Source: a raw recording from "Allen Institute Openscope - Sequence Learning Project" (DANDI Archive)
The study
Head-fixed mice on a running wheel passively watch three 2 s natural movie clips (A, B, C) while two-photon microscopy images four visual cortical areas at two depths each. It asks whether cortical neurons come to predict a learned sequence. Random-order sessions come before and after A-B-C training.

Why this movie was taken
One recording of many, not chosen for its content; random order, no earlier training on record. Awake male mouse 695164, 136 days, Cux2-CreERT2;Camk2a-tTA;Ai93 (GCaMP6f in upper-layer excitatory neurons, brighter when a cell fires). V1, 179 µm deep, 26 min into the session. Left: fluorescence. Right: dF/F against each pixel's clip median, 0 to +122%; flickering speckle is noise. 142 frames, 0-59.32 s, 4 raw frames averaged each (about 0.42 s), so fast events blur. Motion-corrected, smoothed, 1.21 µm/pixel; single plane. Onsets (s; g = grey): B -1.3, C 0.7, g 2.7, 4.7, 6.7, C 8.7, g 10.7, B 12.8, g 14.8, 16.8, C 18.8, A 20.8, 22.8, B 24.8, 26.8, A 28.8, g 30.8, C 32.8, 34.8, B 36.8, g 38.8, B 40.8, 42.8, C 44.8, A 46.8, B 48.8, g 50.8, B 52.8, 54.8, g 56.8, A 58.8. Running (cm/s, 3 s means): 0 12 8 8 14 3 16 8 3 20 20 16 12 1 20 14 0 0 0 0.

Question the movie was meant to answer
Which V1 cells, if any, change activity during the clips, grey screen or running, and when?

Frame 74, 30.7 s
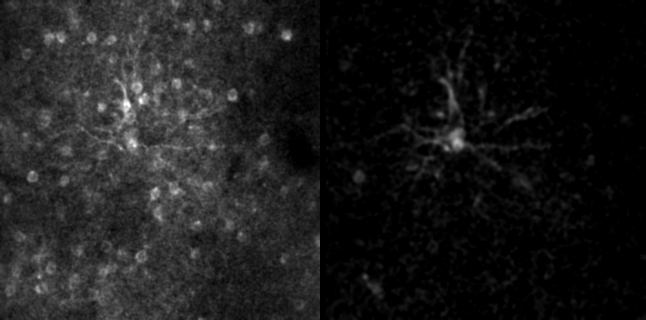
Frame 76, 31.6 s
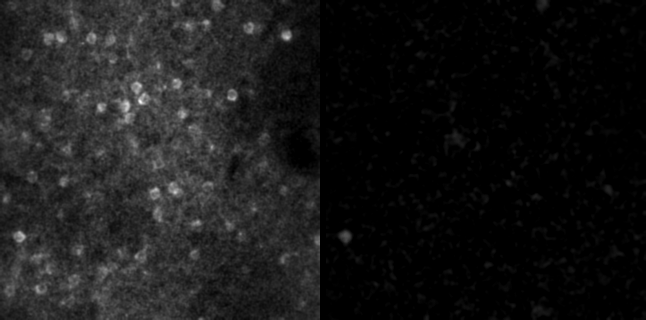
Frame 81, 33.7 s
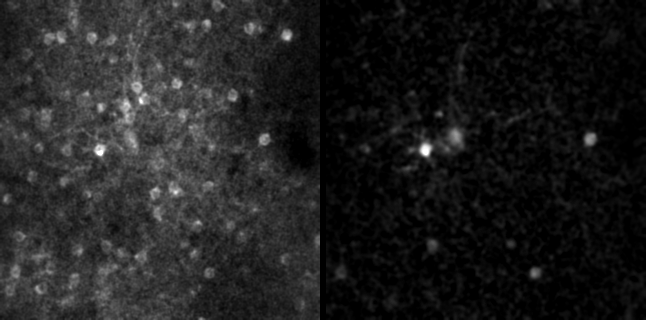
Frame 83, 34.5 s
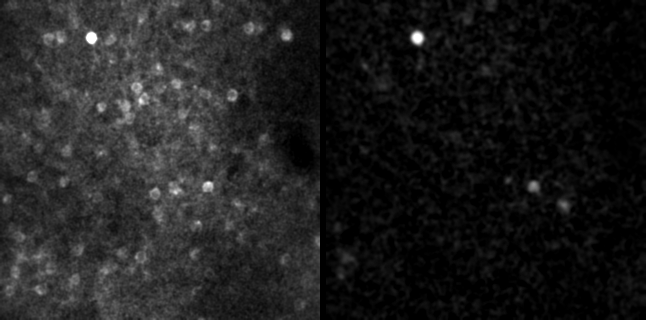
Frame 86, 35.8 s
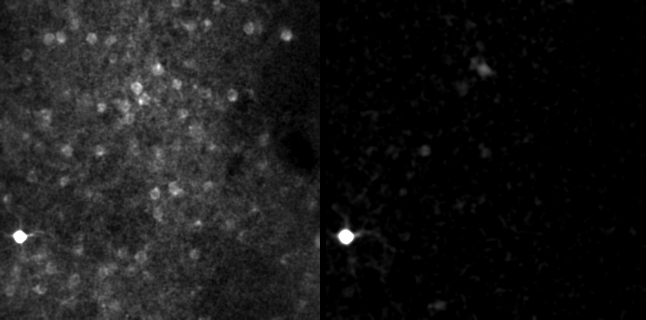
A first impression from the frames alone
Back-to-back C silences the early C cells but spares the late one. Seen: the gap cell reached +65 to +109% in five C showings but only about +20% when C directly followed C (35.3 s). The mid-left neuron was faint at 35.8 s and the arbor was dark, yet the upper-field neuron still fired about 1.4 s into the repeat (36.2 s). Known: stimulus-specific adaptation occurs in V1. Inference: adaptation, or suppression of an immediately repeated input, may act on some cells or on the start of the clip rather than on the whole response. In an untrained random-order session, this would be a baseline against which any learned sequence effect must be separated. Only one C-C pair was recorded here, and the mid-left neuron also missed the C at 44.8 s, so chance is a real alternative.

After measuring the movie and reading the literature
Repeated clip: one weak response, not proven adaptation
When one film clip was shown twice in a row, four mouse visual-cortex cells that usually fire early in the clip fired weakly the second time, but the three of them that still responded to that clip eight days later answered two such repeats normally, so one weak showing does not establish adaptation.

The tests that would decide this, many C-C pairs in the untrained session with pupil and running, cannot be run on a 59 s excerpt. What follows is one event, checked against eight days later.

Clip C drives a timed series of cells in this V1 field. Four fire within about 1.3 s of onset: a cell by the dark gap, a mid-left cell, a lower-field cell and a neuron with a visible arbor. An upper-field cell follows. When C directly followed C, 4 of 4 early cells were low and the upper cell was not. The reader's observation stands. Motion, saturation, neuropil correction and frame averaging do not produce it.

The inference is weaker. C at 44.8 s, which followed B, was nearly as poor: 3 of 6 selected cells fell below 0.4 of their usual size, as in the repeat, and mid-left failed more fully. Late sparing rests on one cell, and a second late-selected cell was weak in the repeat and in two other Cs. The arbor fired 0.2 s into the next clip.

Movie 586 shows the same field after training. Mid-left no longer answered C, and the upper cell now answered B. The other three early cells answered both repeats in a C-C-C run: gap 46, 160, 38%; arbor 28, 25, 37%; lower-field 35, 42, 26%. Two B repeats were also full. Against this, 3 of 6 selected early cells were below 0.4 in the first C repeat, and its high pooled gain (1.37) falls to 0.62 without the gap cell; the second repeat was normal (median 1.19). One non-repeat C was as low as the first repeat. Training and faster running differ, so adaptation confined to the untrained session survives as a rival. In the main movie early gain was 1.18 after grey, 0.50 after another clip and 0.31 in repeats, but clips are mixed and B rests on one cell.

A lower-left cell silent in the other five Cs rose to +130% in this repeat. A change of gaze or state could explain both, but it also fired in an A-A repeat and no eye record was available. That is untested.

Repetition suppression in mouse V1 is known (PMC12803279; there late responses also fell), as are movie responses with steady timing and variable gain (PMC8397750). The record reports no repeat analysis and no linked paper was found. I judge this a real, single weak showing: chance or state about 55%, adaptation about 35%, other causes 10%.

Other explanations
1. Clip-specific adaptation in the untrained session (about 35%). For: main-movie early gain 0.31 in repeats (13 cell-presentations, 5 events), 0.50 after another clip (20, 7 events), 1.18 after grey (24, 6 events). Against: this mixes clips; A cells were low without a repeat too (0.03, 0.08), B repeats rest on one cell (2.1, 0.05, 0.03); in 586, 3 of 3 retestable cells answered the repeats.

2. Adaptation to any preceding movie; may add to 1. For: the same ordering, and C at 44.8 s followed B. Against: C at 0.7 s also followed B and had gain 0.89. In 586 after-other-clip gain was 0.89, grey 1.01, repeat 1.17.

3. Response to the scene change, smaller from C to C. For: in the main movie the arbor fired near some A and B onsets and at the C-to-B change. Against: in 586 the arbor fired in 7 of 7 Cs, including 2 of 2 repeats, with no A or B event over threshold.

4. An early-versus-late rule: rests on 1 cell; not established.

5. Processing artefact: frames 77-92 shift 0.2 px or less, normal correlation, no duplicates, no gap-cell saturation. Four-frame averaging blurs timing, but the phase-tolerant integral falls too (gap 0.08 v 0.35-0.66), and neuropil weights of 0, 0.7 and 1 agree. The median baseline is common to all presentations. The 59 s excerpt, with one C-C pair, could make chance look like a rule.

6. Running: unlikely; about 16 and 12 cm/s around the repeat, within the movie's range.

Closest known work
Nearest: PMC12803279 (opened, passages). Mouse V1 two-photon and LFP; an immediately repeated grating is attenuated in early (0-175 ms, d=-0.21) and late (210-350 ms, d=-0.55) windows. Same: attenuation with immediate repetition in mouse V1. Differs: gratings, structured sequences, shorter windows, late part not spared.

PMC8397750 (opened, passages). Mouse V1 L2/3 natural-movie responses are brief episodes, precise in time and variable in gain across trials and weeks; episodes of one neuron vary differently. Same: fits single failures here and the upper cell's changed preference. Differs: no immediate-repeat versus other-predecessor test in the passages read.

PMC5298877 (opened, no matching passage; abstract). In awake naive mice, cells that adapted to contrast under anaesthesia maintained or increased activity. Differs: contrast adaptation.

PMC8674536 (not opened; abstract). Stimulus-specific repetition decreases in macaque V1. Differs: species, many repetitions.

Left as new: only the untested possibility that repeats of a natural clip weaken its first second and spare the rest.

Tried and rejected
- Motion, focus, saturation, duplicate frames, neuropil weight and sampling phase do not account for the drop.
- A first gain script failed on a variable error and gave no result.
- Pooling all five movies gave no consistent rule: early repeat 0.84 (53 cell-presentations, median 0.40, 38% below 0.3), after another clip 0.77 (80; median 0.68, 19%), after grey 1.09 (44; median 1.06, 23%); late 0.68, 0.67, 0.86. The medians favour a repeat effect while the pooled means do not; pooled means are driven by large responses. Mice, depth, training and running are mixed.
- Main-movie A-A repeat: 4 of 4 selected cells below 0.4 (pooled 0.15), but A at 28.8 and 46.8 s was as low.
- 092: early repeat 0.34 and late 0.27, but other presentations were mostly low too.
- 524 and 284 had no usable selected early cell, so their silence is not evidence.
- Against the gaze or state reading: there is no eye record; the lower-left cell was not purely grey-driven (86% in the A-A repeat at 24.0 s, 0.15 or more in 7 of 10 grey periods) and in 586 it was active in 1 of 7 grey periods and 0 of 7 Cs.

